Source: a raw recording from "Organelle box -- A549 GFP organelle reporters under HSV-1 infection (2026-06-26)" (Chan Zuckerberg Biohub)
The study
Live A549 human lung adenocarcinoma cells, each well carrying one GFP-tagged organelle marker, were left uninfected or given mCherry-tagged herpes simplex virus 1 (HSV-1) at MOI 3 and imaged on a spinning-disk confocal.

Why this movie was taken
It is one of 32 infected fields (wells B5, C5) with this marker; 9 uninfected fields (well A5) are the controls. The collection records organelle reporters during infection; this field was not chosen for what it shows. Top left: GFP-tagged G3BP1, a marker for stress granules (maximum projection, which may not span the cells' whole depth). Top right: label-free phase, reconstructed from brightfield, one plane. Bottom left: the virus's mCherry, which fills infected cells, one plane. Bottom right: Hoechst (DNA), one plane. Seven frames, at 0, 3, 6, 9, 12, 15 and 18 h after virus was added; 0.352 µm per pixel. Fluorescence is shown at gamma 0.7 with fixed contrast; the brightest parts can saturate. Bleaching, drift and focus are uncorrected, and cells can move, divide or detach unseen between frames.

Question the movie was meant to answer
Do the G3BP1 signal, cell shape, viral mCherry and DNA staining change over 18 h after virus is added, and if so when and in which cells?

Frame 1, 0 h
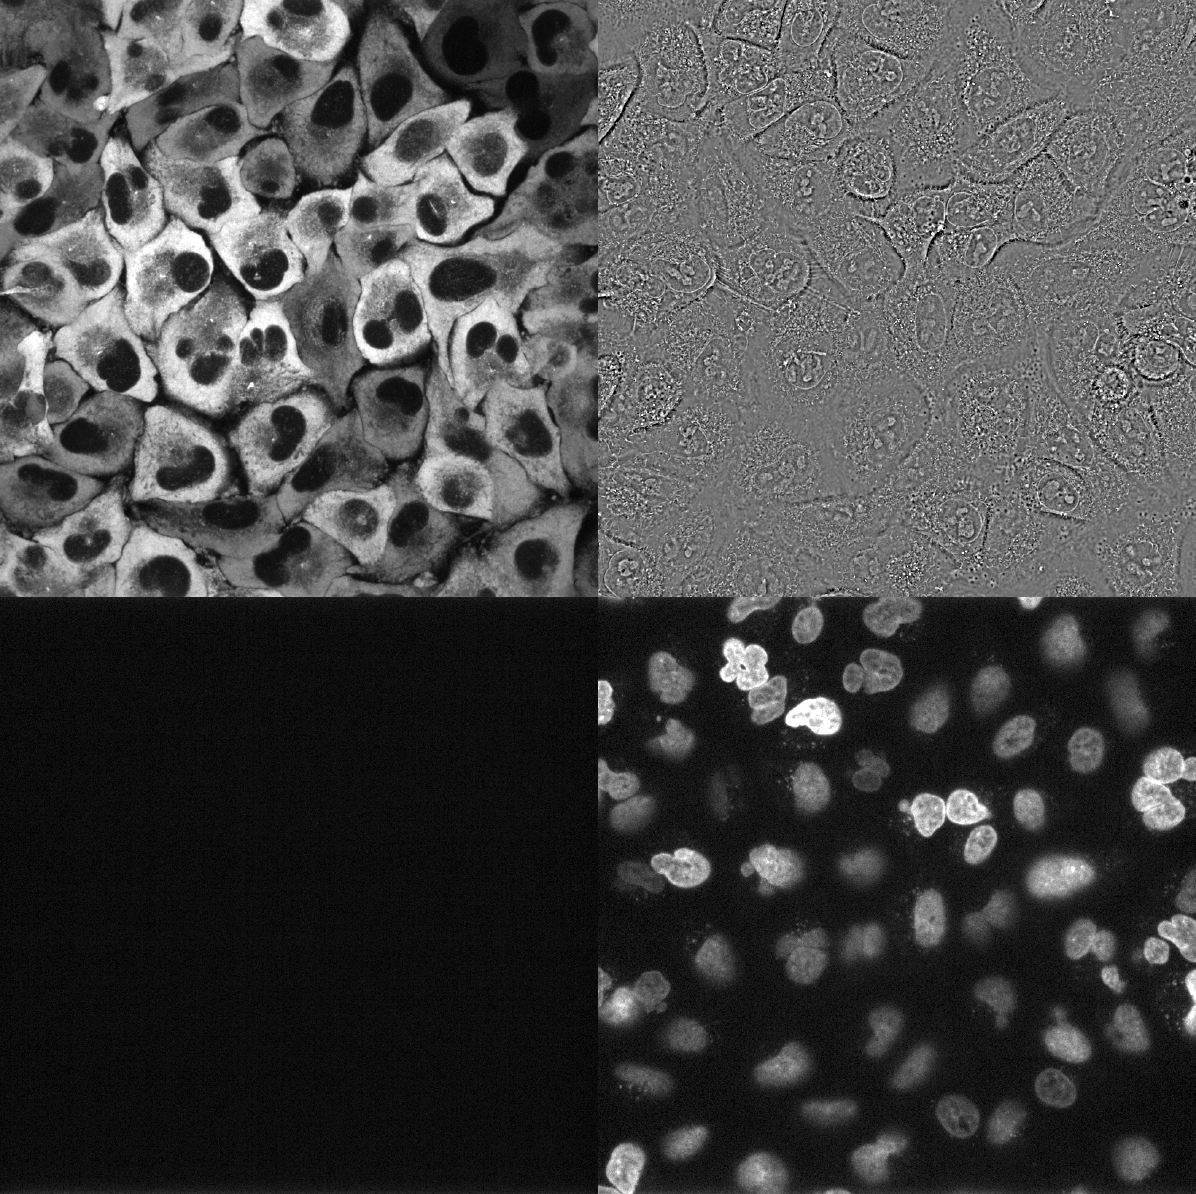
These A549 lung carcinoma cells form a nearly confluent sheet at the moment HSV-1 is added, and they look unstressed and not yet infected. G3BP1 is an RNA-binding protein that normally stays dispersed in the cytoplasm. When translation stalls, for instance after PKR senses double-stranded RNA and phosphorylates eIF2α, mRNA released from ribosomes lets G3BP1 condense into stress granules. In other work, HSV-1 counters this pathway: ICP34.5 helps dephosphorylate eIF2α, Us11 restrains PKR, and the vhs nuclease degrades RNA. The movie can therefore show whether granules form, or stay suppressed, as the virus expresses its genes and replicates its DNA in the nucleus.

For now G3BP1 fills the cytoplasm smoothly and is largely excluded from nuclei, with only rare specks that fall short of a stress-granule response. Its level differs severalfold between neighbours, probably reflecting uneven reporter expression. No cell shows mCherry above background, as expected before viral gene expression. The cells are spread and mostly in contact, with nucleoli visible in many nuclei. Many nuclei are lobed or multiple before any viral effect could develop, so such shapes cannot later be credited to HSV-1. Hoechst also varies between nuclei, through DNA content, compaction, dye uptake or position relative to the single focal plane.

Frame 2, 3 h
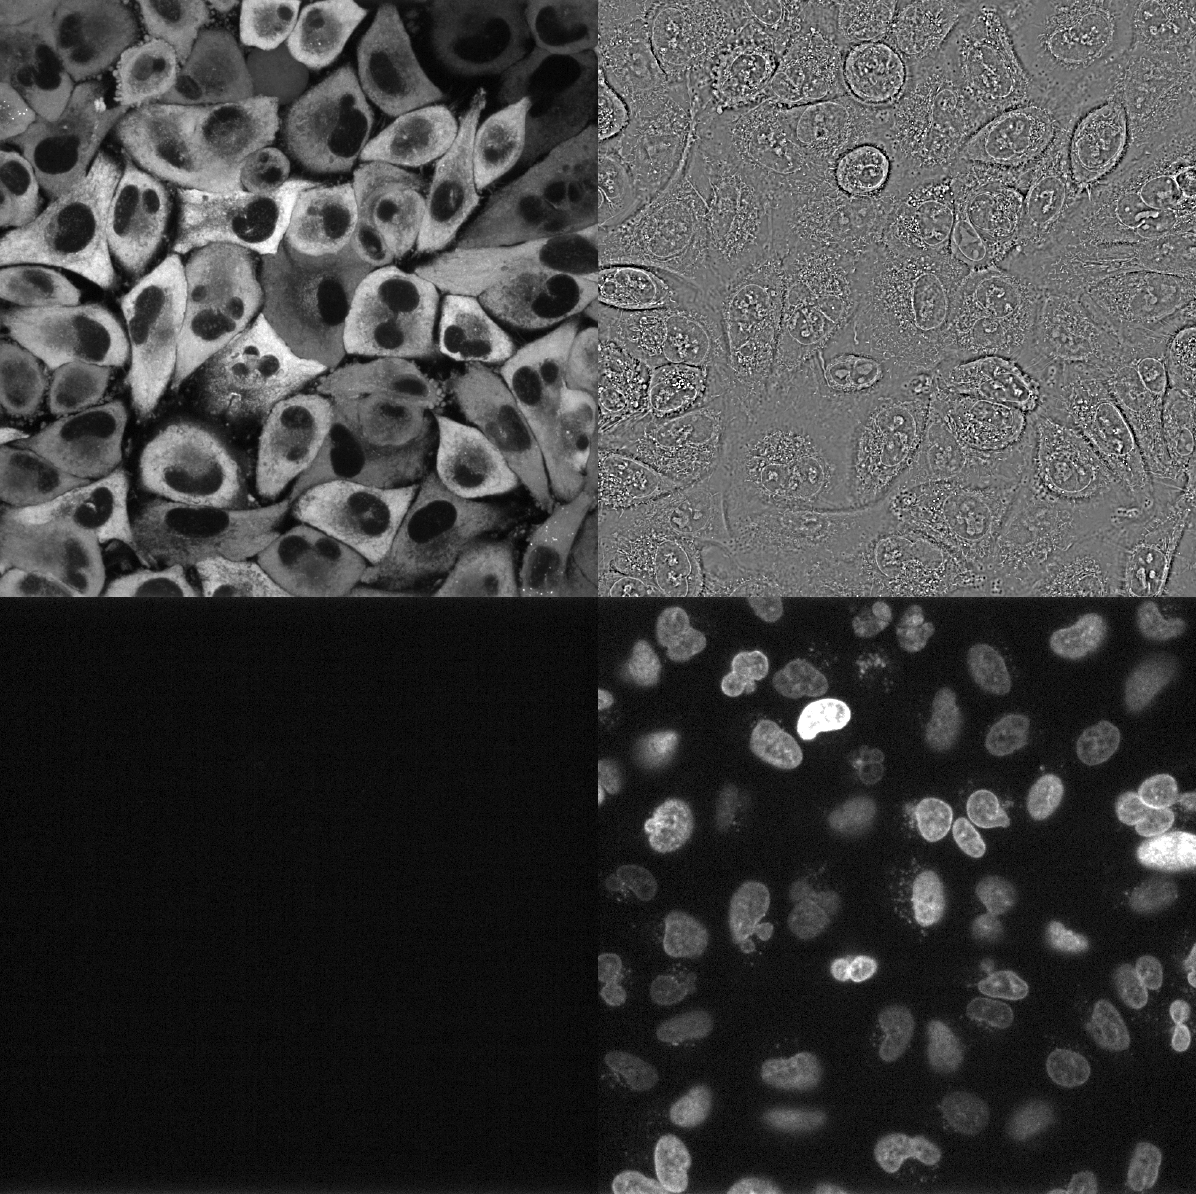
The sheet is loosening and rearranging, while the stress-granule pathway stays off in nearly every cell. Several cells have drawn in or elongated, widening the gaps between neighbours, and a few look rounder with sharper edges in phase; one near the top has a spiky rim that suggests retraction, and another fully round one shows no G3BP1-poor nucleus and might be dividing. Uninfected cells in the control wells do not round up or draw apart as a population over the same 3 h, so HSV-1 entry and early gene expression, or something in the inoculum, probably contribute. Those wells began sparser, however, so crowding could also matter.

G3BP1 remains smoothly cytoplasmic in most cells, so there is no sign of a widespread translational arrest. The exceptions are a cell near the lower right edge and one at the upper left edge, which now carry clusters of bright G3BP1 specks that may be small stress granules. Viral mCherry is still at background, so these cells cannot be called infected. Nor are the others shown to be uninfected: virus may already have entered, with too little mature mCherry to detect. Nuclei show no consistent change in Hoechst pattern.

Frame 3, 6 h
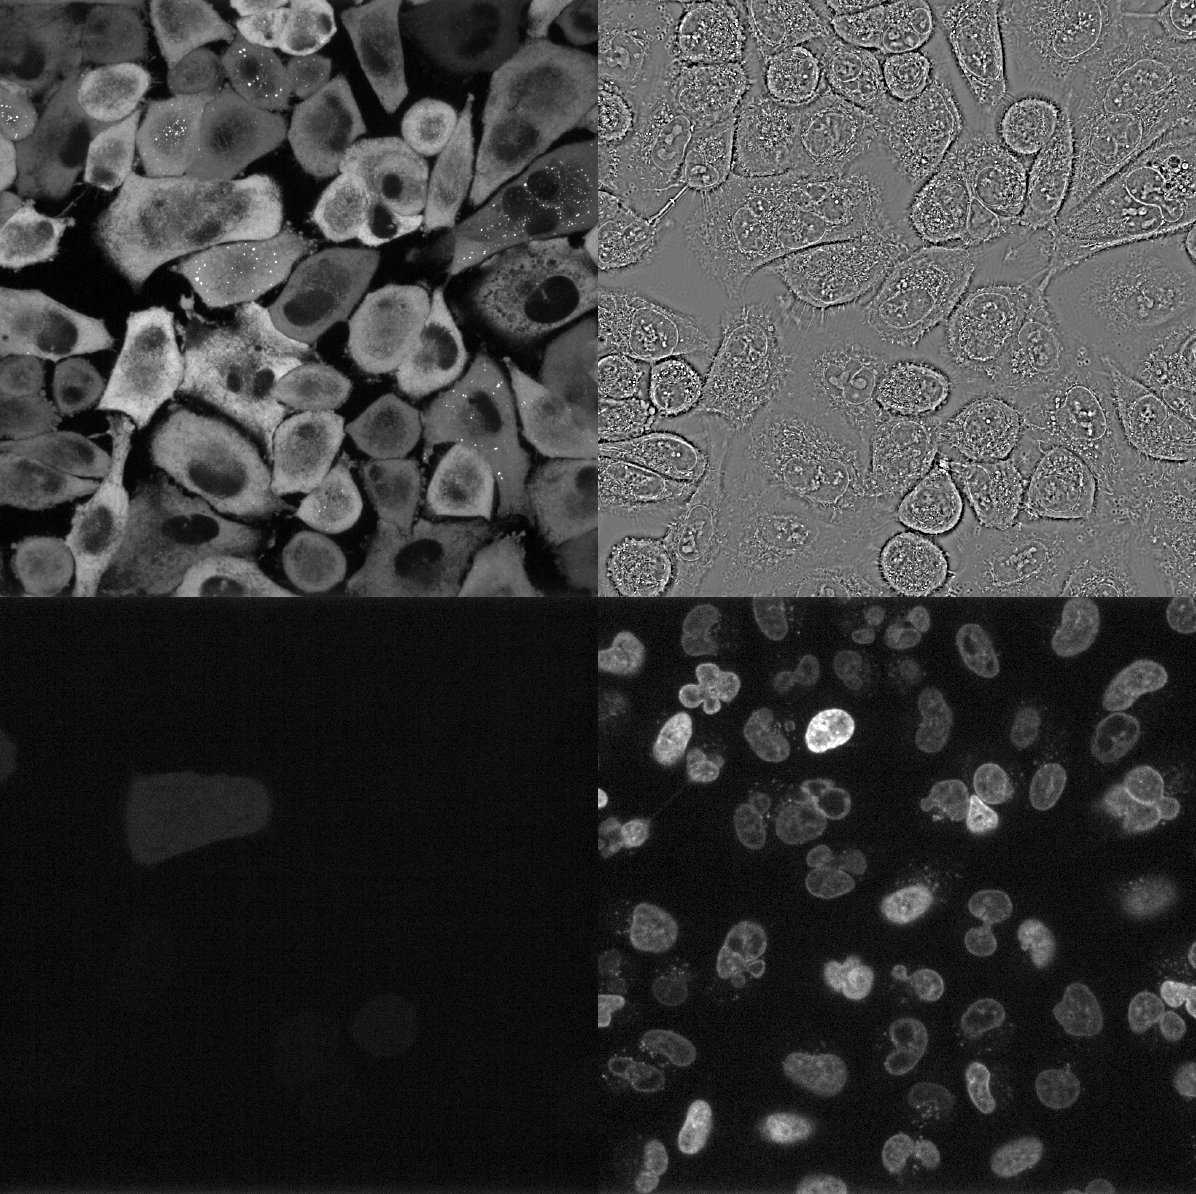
By 6 h the virus is expressing its genes visibly, but only in some cells: mCherry fills one large multinucleate cell and another cut by the left edge, and is just above background in a few others. The cells are also pulling away from the substrate and one another. Many have become rounder with sharp phase edges, some trail thin retraction fibres, and bare gaps are wider. Uninfected wells instead spread to fill their gaps, so this fits HSV-1 remodelling the cytoskeleton and adhesion, though many retracting cells have no detectable mCherry. Rounding stacks cytoplasm above nuclei in the projection, so weaker G3BP1 exclusion need not mean nuclear entry.

G3BP1 now condenses into scattered bright puncta, about half a micrometre across, in roughly half a dozen cells. They may be small stress granules formed as translation stalls, or the RNase L-dependent bodies that double-stranded RNA induces in A549 cells, which also contain G3BP1 but need neither PKR nor eIF2α phosphorylation (PMC7008361). None has clear mCherry, although one rounded cell with a few specks is just above background; the other mCherry-positive cells keep G3BP1 diffuse. Viral countermeasures may be preventing granules there, stalled translation may be limiting mCherry in granule-bearing cells, or these may be uninfected. A few nuclei, including the multinucleate cell's, show Hoechst-poor centres, possibly early replication compartments.

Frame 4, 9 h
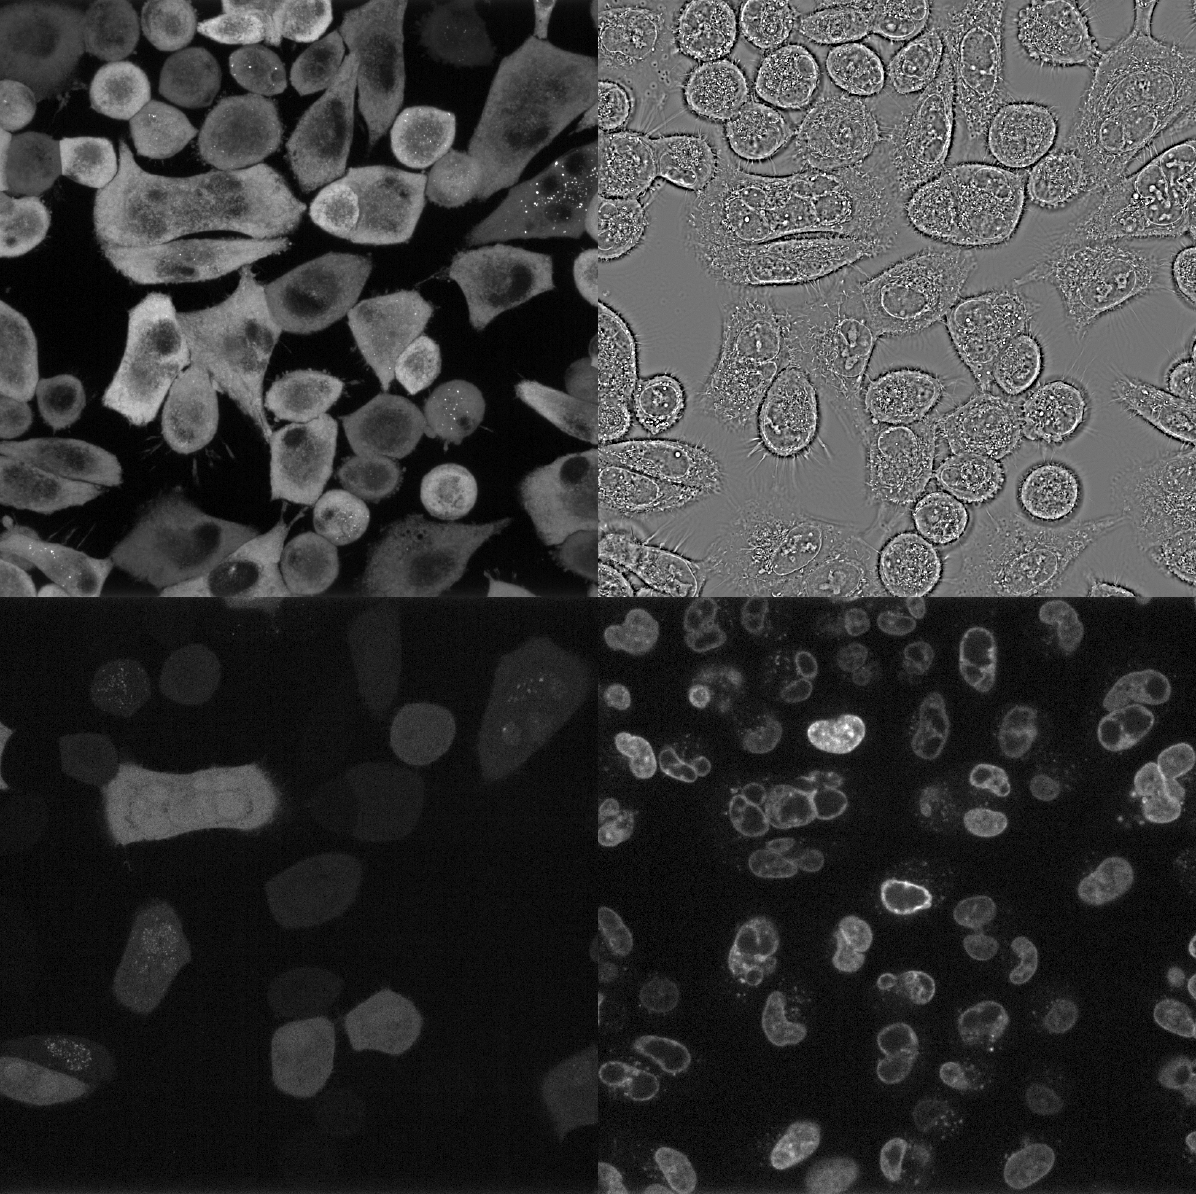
Infection has moved into broad viral gene expression, and chromatin is being pushed aside in many nuclei. mCherry is now detectable in well over a dozen cells and has risen sharply in the large multinucleate cell that led at 6 h, so the cells are out of step. Several also show mCherry specks over their nuclei, perhaps viral assembly sites if the reporter is fused to a virion protein. Hoechst-poor centres with bright rims are now common, including in mCherry-positive cells. One evenly bright nucleus became a ring within 3 h, which supports growing replication compartments.

G3BP1 does not condense more widely. The granules beneath the multinucleate cell have mostly dispersed without clear mCherry, so they were reversible; other mCherry-negative cells still hold them. One rounded mCherry-positive cell shows a few small specks, so suppression may be incomplete.

Rounding and retraction intensify, even in cells without detectable mCherry, leaving fibres on bare substrate; early infection or neighbour effects could explain those.

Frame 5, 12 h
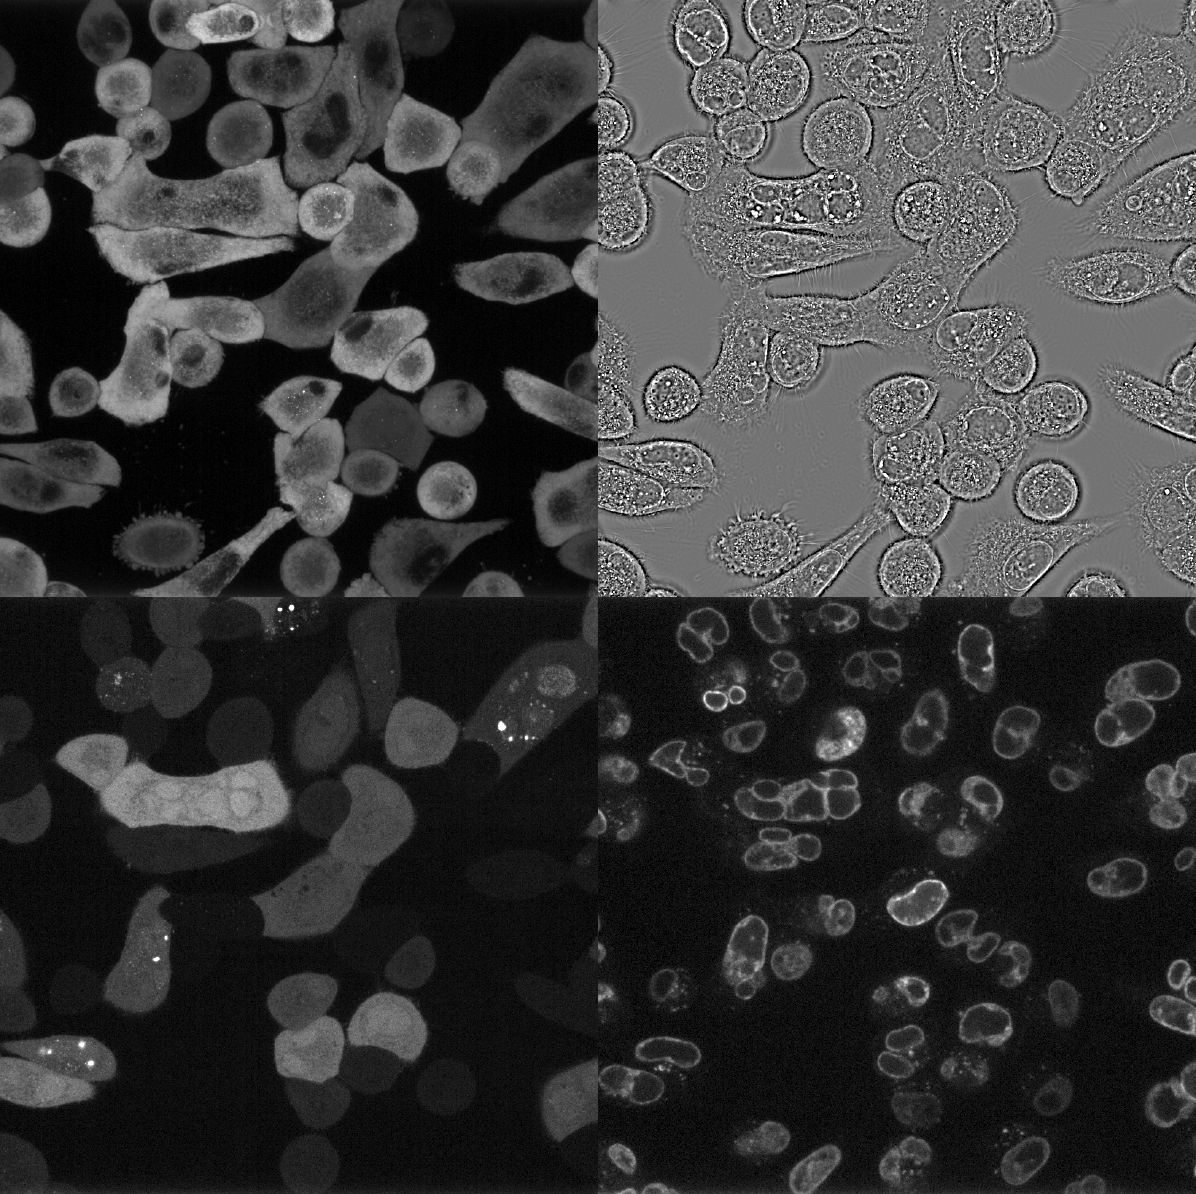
Infection now reaches a large share of the sheet, and the nuclei are being reorganised around what are probably viral replication compartments. mCherry has risen in cells already positive and appears faintly in many that lacked it, so some earlier "negative" cells were probably infected but lagging. Among them is the cell beneath the large multinucleate one: it carried G3BP1 granules at 6 h without mCherry, so its granules probably arose early in infection. Nuclei in the multinucleate cell hold clearly more mCherry than the surrounding cytoplasm, and their DNA forms thin rims around enlarged, Hoechst-poor interiors, a pattern now seen in about seven of ten nuclei. In several cells the mCherry specks have given way to fewer, larger, brighter bodies, perhaps viral protein clustering or reporter aggregates.

The G3BP1 granules of the upper-right cell have dispersed without clear mCherry, again showing reversibility; small specks persist in a few mCherry-positive cells, so suppression looks strong but incomplete. One strongly positive cell has lost about 40% of its G3BP1 signal in 3 h along with its nuclear exclusion. Its cytoplasmic level falls to the nuclear level rather than the nucleus filling up, which favours loss of the reporter, possibly through host shutoff, over simple leakage into the nucleus.

Retraction continues: a spread, mCherry-negative cell near the bottom has contracted to a spiky oval.

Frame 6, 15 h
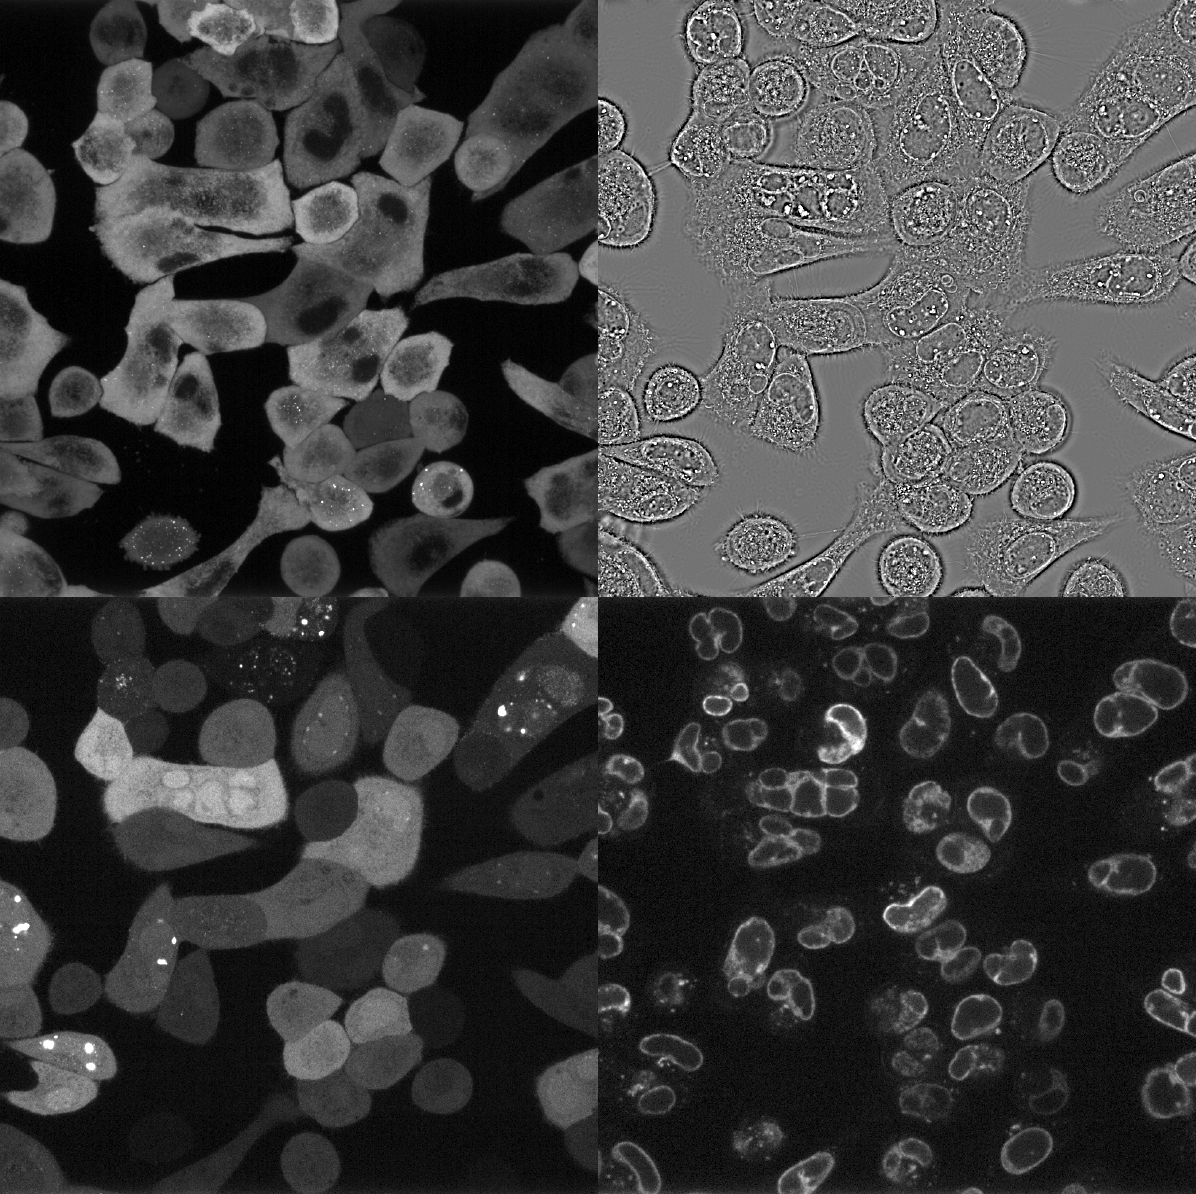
Infection now reaches almost every cell, and late starters are repeating the sequence seen in the leaders. One cell above the large multinucleate cell shows it clearly: its mCherry rises several-fold from a faint level to a moderate one, while its mottled, bright nucleus, already hollowing on one side, becomes a chromatin crescent around a Hoechst-poor interior, probably an expanding replication compartment. The multinucleate cell near the right edge, rich in G3BP1 granules at 6 and 9 h and cleared by 12 h, now has unmistakable mCherry, so it too probably made its granules early in infection.

G3BP1 condenses afresh in a few cells. The spiky oval cell, diffuse at 12 h, is now peppered with small granules, and two rounded cells nearby carry more or brighter ones, all with faint to modest mCherry. A binucleate cell with modest mCherry and a neighbour with stronger mCherry also carry small granules, so viral gene expression does not exclude them, although the very brightest cells stay mostly diffuse. Perhaps dsRNA triggers PKR or RNase L before viral countermeasures build up, or stalled translation limits mCherry; the frames cannot separate these.

Retraction is not one-way: several rounded cells have flattened and regained contacts, despite rising mCherry. Their nuclei again stand out as G3BP1-poor, supporting the view that rounding had masked exclusion.

